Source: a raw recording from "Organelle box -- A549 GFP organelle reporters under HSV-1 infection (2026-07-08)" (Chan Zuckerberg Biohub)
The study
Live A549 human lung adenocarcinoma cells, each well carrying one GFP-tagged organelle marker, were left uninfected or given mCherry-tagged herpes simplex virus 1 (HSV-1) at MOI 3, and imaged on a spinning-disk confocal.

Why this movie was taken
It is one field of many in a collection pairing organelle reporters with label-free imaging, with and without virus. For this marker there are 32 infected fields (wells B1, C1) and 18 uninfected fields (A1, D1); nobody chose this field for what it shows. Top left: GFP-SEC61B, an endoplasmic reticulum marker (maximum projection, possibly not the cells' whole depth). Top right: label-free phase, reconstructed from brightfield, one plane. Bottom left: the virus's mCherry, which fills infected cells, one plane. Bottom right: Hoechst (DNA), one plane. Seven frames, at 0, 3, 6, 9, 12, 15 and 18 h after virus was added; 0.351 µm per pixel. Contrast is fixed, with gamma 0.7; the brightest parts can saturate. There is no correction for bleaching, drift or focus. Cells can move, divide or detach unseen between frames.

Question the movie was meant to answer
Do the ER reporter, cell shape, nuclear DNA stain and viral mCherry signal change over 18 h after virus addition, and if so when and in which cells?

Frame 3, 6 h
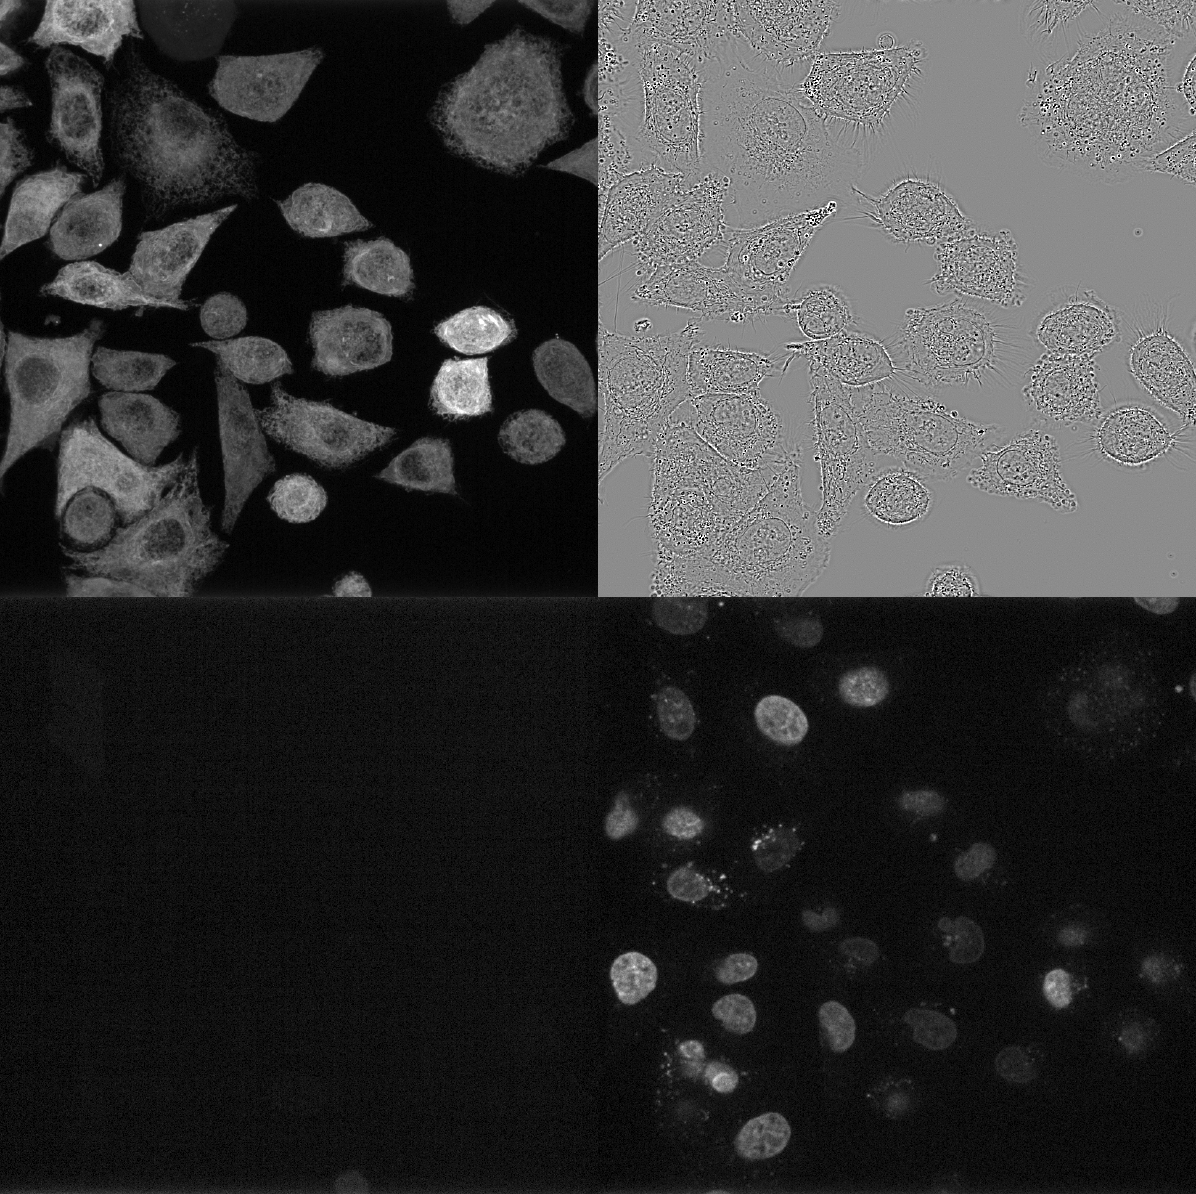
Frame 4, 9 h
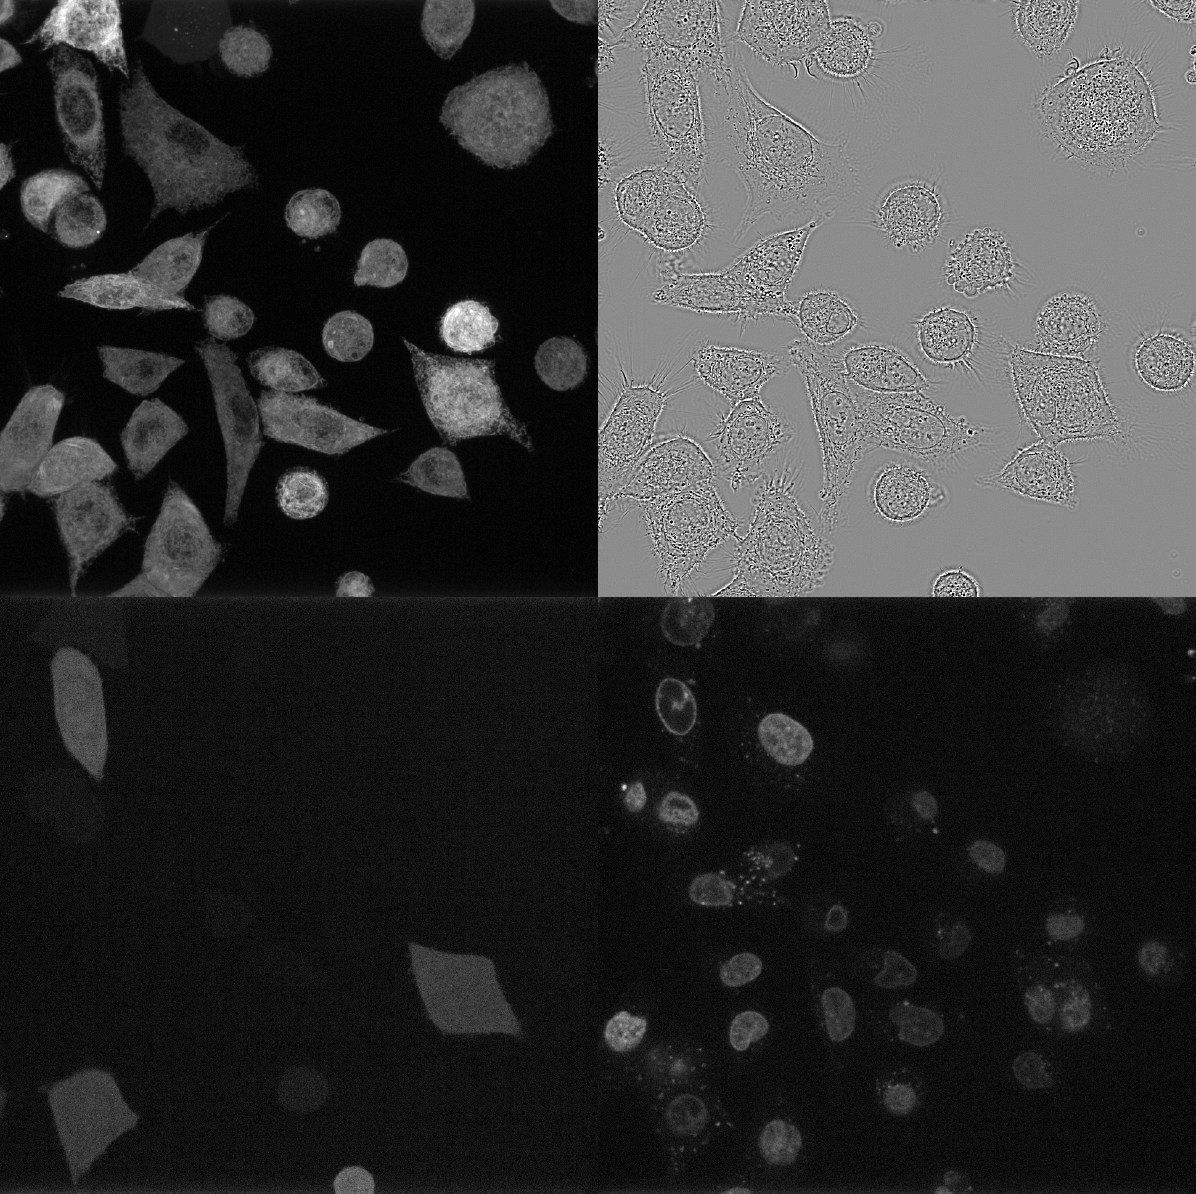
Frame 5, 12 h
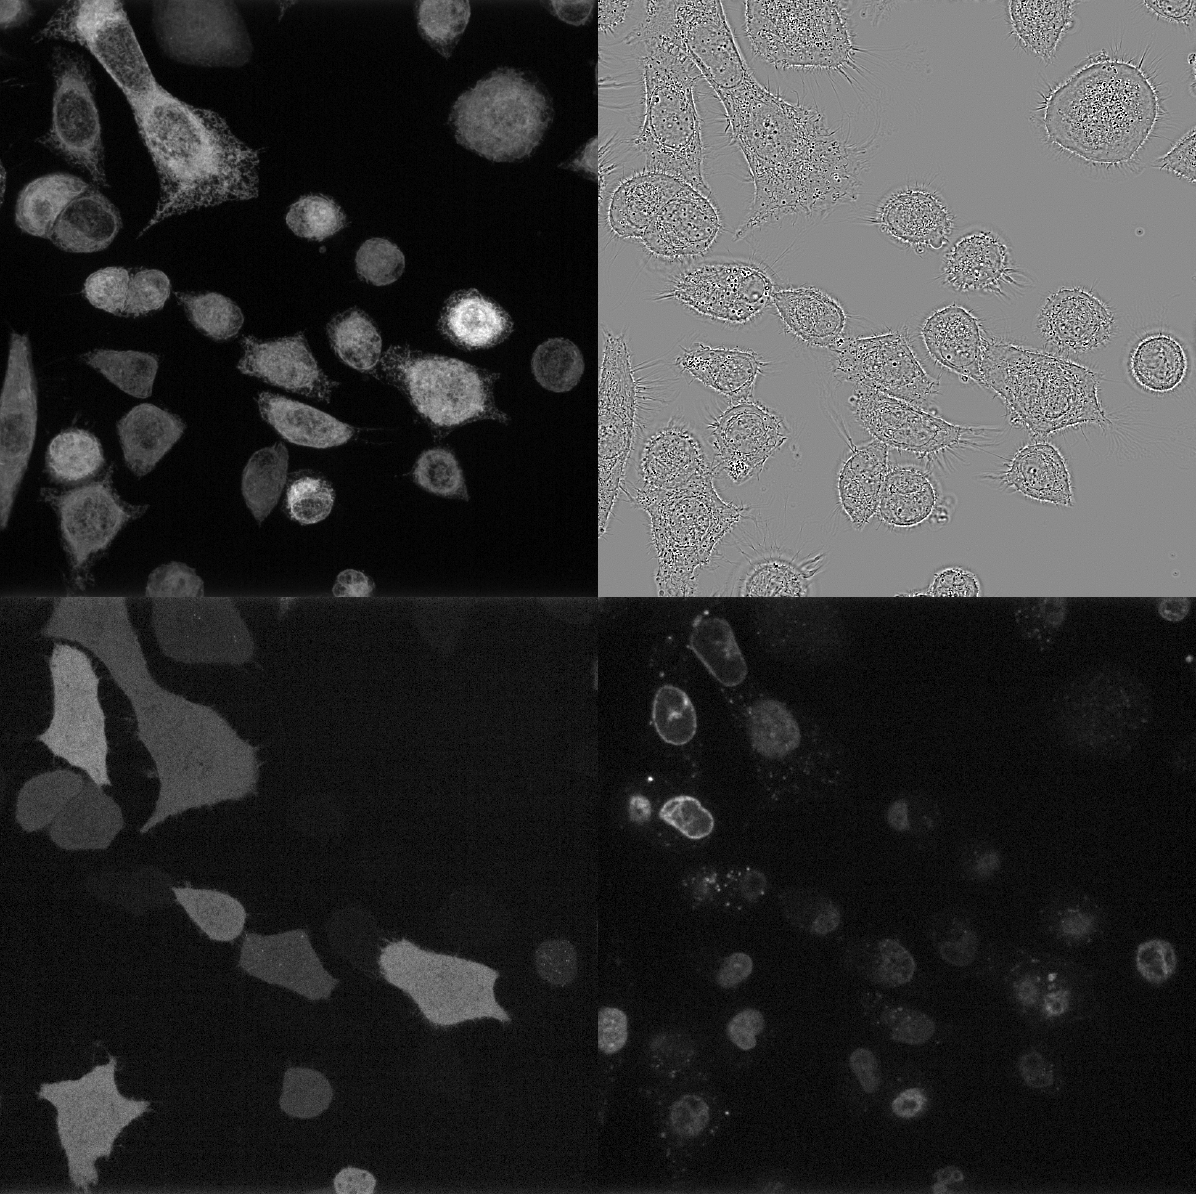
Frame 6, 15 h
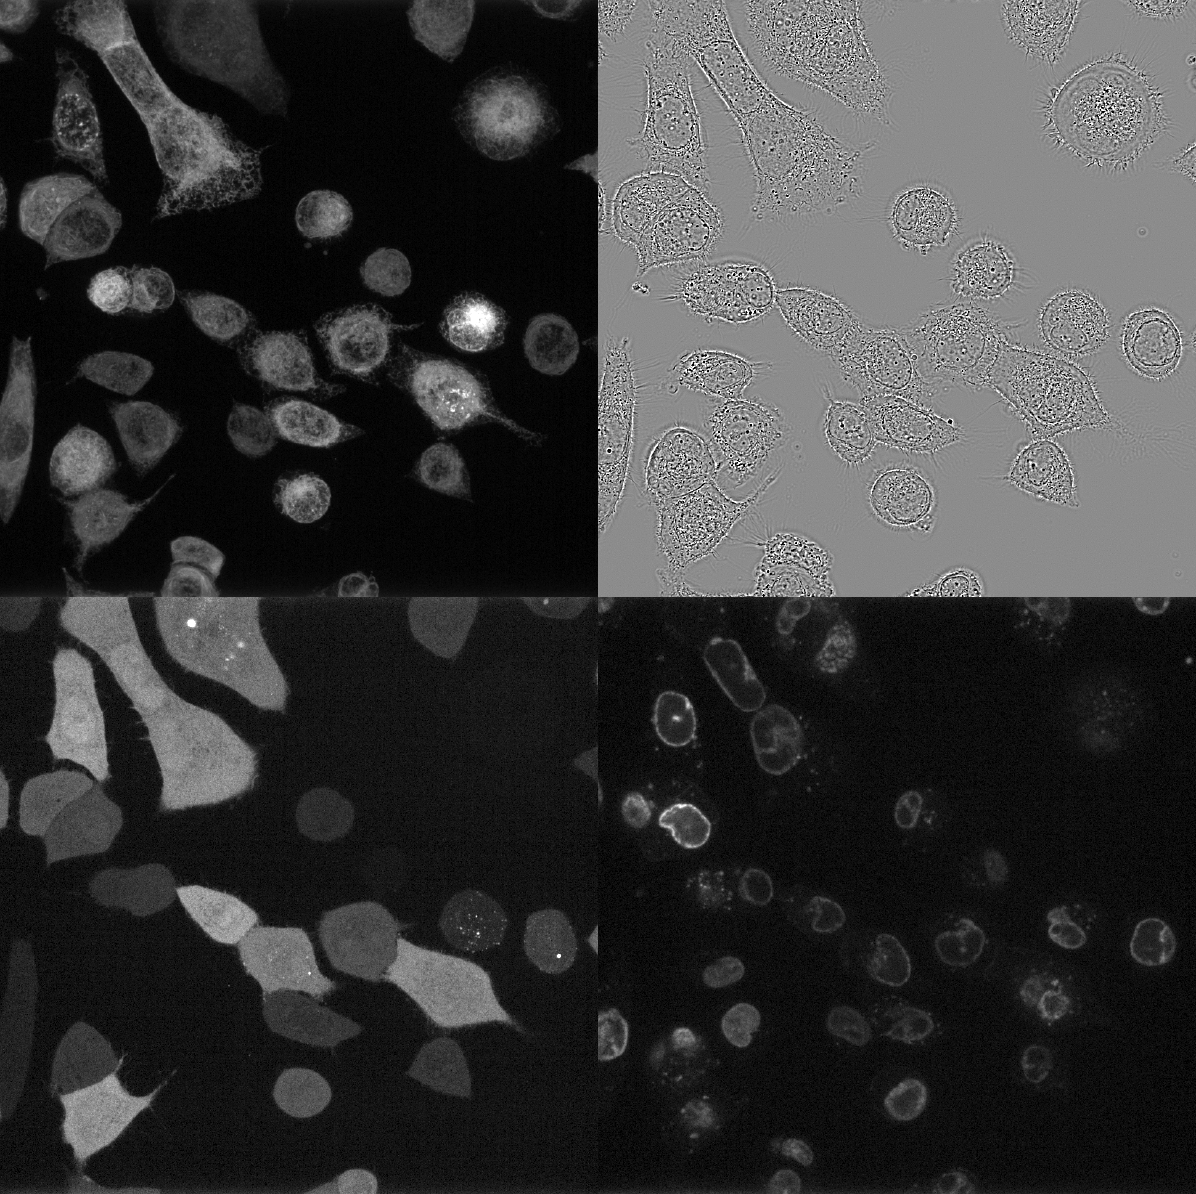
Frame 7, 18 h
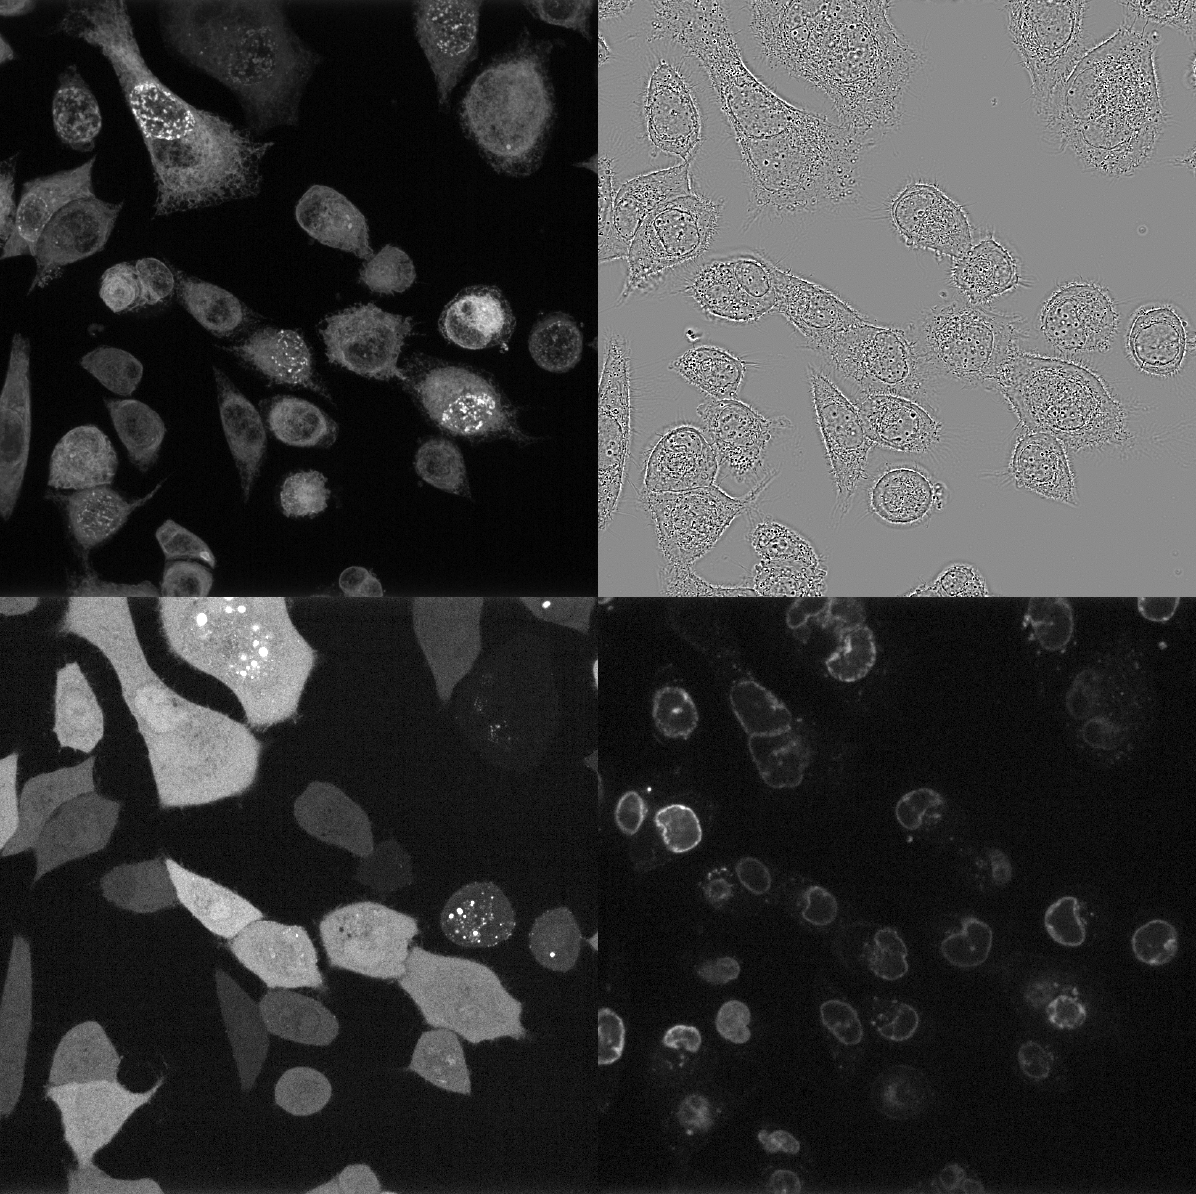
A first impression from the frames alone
Rounding comes before detectable viral expression and partly reverses as expression rises. Frames: many cells round at 6-9 h without clear mCherry, then several respread at 15-18 h after turning positive. The large upper-right cell respreads as it becomes faintly positive. Late infection is usually expected to round cells progressively, so the order looks inverted. Three uninfected fields examined in earlier notes did not round. Inference: an early response to virus entry, an immediate-early protein or the inoculum causes temporary loss of adhesion, and a later viral or cell programme restores it.

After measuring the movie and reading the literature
Infected cells round first, some later respread
In four fields given herpes simplex virus, 31 of 55 tracked lung cells rounded at 6-12 hours, 27 of them before the virus's red marker was detectable, and about 11 of those 31 later partly flattened out again; what causes either step was not tested.

The causal tests come first because they are missing: no virus-free or inactivated inoculum, viral mutant or adhesion marker exists here, and single-cell area jitter could not be measured in the crowded controls. What follows is about order, not cause.

The order the first reader saw is real. In the main movie a centre cell falls from 845 to 272 µm² between 3 and 9 h and becomes circular while its mCherry is indistinguishable from background; by 18 h it covers 624 µm² and its mCherry is 124 grey levels above background. Phase, which is not a projection, shows it flat, balled, and flat again. The large upper-right cell shrinks from 1883 to 696 µm² and regains 1017 µm² as mCherry becomes faintly detectable.

Across four infected fields in two wells, 31 of 55 tracked cells were round at 6-12 h, 27 before detectable mCherry. Twelve of the 31 regained more than a quarter of their area, 11 after removing a suspect track. Respreading was commoner in well C1 (8 of 12) than B1 (4 of 19). Neither uninfected field rounded.

Growth beyond 15% occurred in 4 of 95 intervals ending mCherry-negative and 35 of 150 ending positive; from 9 h on, 1 of 34 against 29 of 131. Intervals share cells, and negatives are mostly early.

Several measurements count against a viral restoring programme. Regained area does not significantly follow final mCherry. Most positive intervals show no growth, and strongly positive cells do not grow at 15-18 h. Cells positive by 6-9 h shrink again by 18 h, and the population's cover does not recover. Early expressers did round less often, 8 of 20 against 10 of 13 for the latest.

'Before viral expression' is not shown: the reporter's promoter is not stated and frames are 3 h apart. Nor can virus be separated from inoculum. Two cells never mCherry-positive also shrank, which suits an inoculum or entry effect as well as abortive infection. Against a simple handling shock, cover is almost unchanged at 3 h.

HSV-1 cell rounding is well known. The nearest opened paper, PMC5215335, reports that pUL7-pUL51 stabilises focal adhesions and delays rounding in fixed cells. I found no report of live cells rounding then respreading during HSV-1 infection in a limited search. My reading: infection-linked early retraction, then partial readhesion of a minority; a viral cause of the readhesion is possible, about 30%.

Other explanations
1. Transient response to inoculum or handling, with spontaneous recovery. Needs a virus-free inoculum; not available, and whether controls were mock-treated is not recorded. For: many cells retract in the same 3-9 h window whatever their mCherry onset; two main tracks with no mCherry to 18 h also shrink (571 to 318, 399 to 250 µm²). Against: cover is nearly unchanged at 3 h; 4 of 95 mCherry-negative intervals show growth. About 25%, not excluded.
2. Ordinary early cytopathic effect with a lagging reporter, plus shape fluctuation. About 70% for the rounding. For respreading about 15%: growth is concentrated in positive intervals, but most negative intervals are early, so time and mCherry are partly confounded, and control jitter is unmeasured.
3. Mitotic rounding and respreading. Against: many cells stay round over several frames with no condensed chromosomes. About 5% overall.
4. Tracking errors. One of 12 respreading tracks is suspect. The clearest main cells were followed by eye in GFP and phase; the other fields' tracks were automatic. Cannot explain the centre cell. About 5% for the whole result.
5. Display and projection. The GFP outline is a maximum projection, so depth outside the stack could alter an outline; phase, not a projection, shows the same change in the centre and upper-right cells. Late GFP dimming would shrink outlines. mCherry is one plane, but far-right and other cells read clearly positive while still round, so the plane does not simply miss round cells. About 3%.
6. Contact or fusion enlarging cells. Possible for the centre cell, unlikely for the upper-right cell. About 10%.

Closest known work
Nearest opened: PMC5215335 (passages): HSV-1 pUL7-pUL51 localises to and stabilises focal adhesions; deletion viruses round cells faster by 16 h. Same: a viral activity opposes rounding. Differs: fixed cells, HFF-Tert for the shape work, no round-then-respread sequence. Left as new: only the live order in A549 cells, rounding before detectable reporter and partial later regain in about 11 of 31 rounded cells.
PMC10317221 (opened in passages): HSV-1 rounding in fibroblasts fails with VP22-null virus. Same: rounding as cytopathic effect. Differs: read at about 20 h onward, no reversal.
PMC10385634 (opened in passages): ICP4-associated Rap1b activation and F-actin remodelling in corneal cells. Differs: no rounding or respreading in the passages read.
Not opened, abstract openings only: PMC13431605 (US3 and F-actin remodelling); PMC5686157 (mouse cytomegalovirus M25 and rounding); PMC5671993 (HSV-1 expression onset varies by more than 3 h between cells); PMC6570482 (HSV-1 live imaging with single-cell RNA).

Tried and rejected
First whole-field segmentation merged crowded cells; its round fractions are not used. Controls could not be segmented per cell, so they rest on cover, isolated round bodies (at most 2 per frame) and viewing. The pooled correlation of regained area with 18 h mCherry (rho 0.50, p 0.004) used minimum-frame selection; without it rho is 0.30 (p 0.22) and 0.40 (p 0.10), so it is dropped. One respreading track is suspect and removed from the headline. One hand-listed main track has a bad 6 h outline (area 0, form factor 1.75) and is not used. Tracks from crowded areas were often lost (5 full tracks each in C_1_2 and B_1_1), biasing towards isolated cells. Phase-texture cover is smeared and only supports direction. Hoechst margination, mainly at 12-18 h, was viewed, not measured.

